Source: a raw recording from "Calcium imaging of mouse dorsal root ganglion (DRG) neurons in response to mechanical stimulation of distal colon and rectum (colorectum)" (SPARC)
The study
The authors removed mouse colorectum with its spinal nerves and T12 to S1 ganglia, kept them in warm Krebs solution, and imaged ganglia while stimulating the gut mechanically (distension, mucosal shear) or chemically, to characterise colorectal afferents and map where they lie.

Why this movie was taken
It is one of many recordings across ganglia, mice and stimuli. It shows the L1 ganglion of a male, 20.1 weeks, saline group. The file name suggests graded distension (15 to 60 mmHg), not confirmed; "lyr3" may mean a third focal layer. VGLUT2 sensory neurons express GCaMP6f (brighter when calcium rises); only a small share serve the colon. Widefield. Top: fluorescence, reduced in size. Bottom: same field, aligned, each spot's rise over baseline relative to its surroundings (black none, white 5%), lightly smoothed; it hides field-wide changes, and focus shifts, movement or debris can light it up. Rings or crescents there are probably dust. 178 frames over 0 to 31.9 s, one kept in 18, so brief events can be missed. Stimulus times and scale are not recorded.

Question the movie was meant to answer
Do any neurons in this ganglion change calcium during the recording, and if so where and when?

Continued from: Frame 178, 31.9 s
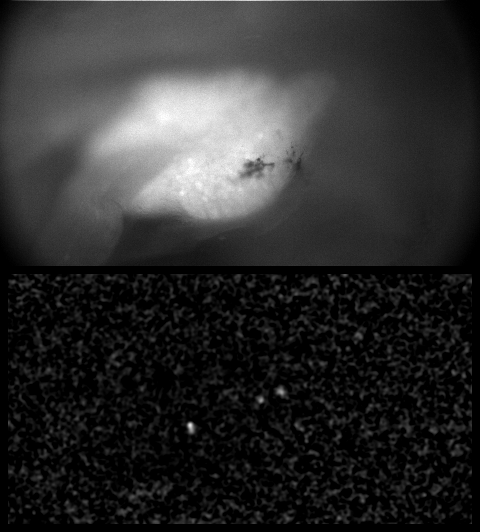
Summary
Sensory neurons in the L1 ganglion carry signals from the periphery to the spinal cord. When spikes invade a soma, calcium enters and GCaMP6f brightens; when firing slows, the soma clears the calcium and the signal fades.

Here most visible somata stayed silent. A neuron near the main pigment patch was raised at 0.0 s, peaked near 2.6 s at about 5%, faded by about 4 s, rebounded briefly, then fired in weak bouts from about 13 s, peaking near 18.4 s. Its neighbour beside the small pigment flecks rose weakly near 1.4, 15.3 and 16.5 s, then strongly from about 19.5 s. It peaked at about 13% at 23.6 s, dipped to about 4% near 25.5 s, peaked again at about 11% at 27.0 s and fell to about 2% by 31.5 s. Such second-long rises probably reflect spike trains of varying rate.

A third neuron, in the lower lobe near its border with the upper lobe, rose clearly from about 26 s, peaked at about 7% at 28.1 s and stayed active. A fourth soma touching it gave two sharp transients, at 29.9 and 31.5 s. Another soma, deeper in the ganglion, gave one brief transient at 20.2 s. Two faint sites along the lobe border, near 7 s and from 13.5 to 17 s, are separate cells if real.

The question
Yes: four neurons very probably change calcium, so the movie answers whether, where and when, though not why. The neuron beside the small flecks is the strongest case (24.9 s). The lower-lobe neuron is clear at 28.3 s, and its adjoining soma at 29.9 and 31.9 s. The neuron near the main pigment patch is weaker but also convincing (0.0 and 18.0 s); the same soma brightens strongly in a mucosal-shear recording of this layer. Silent somata, carried through the same tissue movements, fluctuate by less than about 2%. The last frame has stronger speckle, so its level is less reliable.

Stimulus times are unknown, but the ganglion lurches near 3.2, 7.7, 10.3, 19, 24.7 and 27.3 s. Movement in two other distension recordings of this ganglion has similar timing, which the compared shear recording does not share. These lurches may mark pressure steps; published work with a related preparation used 5 s steps [PMC6513768]. The first strong rise beside the flecks starts soon after the lurch at 19 s, but its second rise, and that of the lower-lobe neuron, begin about a second before the lurch at 27 s. Nothing therefore proves that these cells responded to distension.

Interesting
1. The two pigment-side neurons sometimes change in opposite directions: one fades near 19.5 s as the other rises. Different gut stimuli preferred by each cell, independent firing or local interaction through satellite glia could explain this. The neuron near the main patch is silent or fading after the lurches near 3 and 19 s, yet responds in the shear recording, where the one beside the flecks stays silent. It may prefer mucosal shear to stretch. Confidence is low, because the lurches may exaggerate its fading. Repeating both stimuli with recorded valve times would test it.

2. The neuron beside the flecks loads calcium over several seconds, partly clears it, then loads again. A pressure step, rhythmic gut contraction or intrinsic bursting could cause this. The two bouts are nearly certain, because its first climb continues while the ganglion is still; the cause is unknown. Recording gut pressure and soma voltage together, then silencing the gut nerve, would separate these.

3. The lower-lobe signal becomes elongated at 29.9 and 31.5 s because a touching soma probably joins. Neighbouring DRG neurons can interact through gap junctions, more so after injury or inflammation, but dye coupling was absent in healthy 3-month-old mice [PMC9916822], and this animal, from the saline group, is 20 weeks old. The second soma brightens alone in the shear recording, which argues against tight coupling. That these are two cells is likely; whether they interact is unknown. Dye-coupling tests would decide.

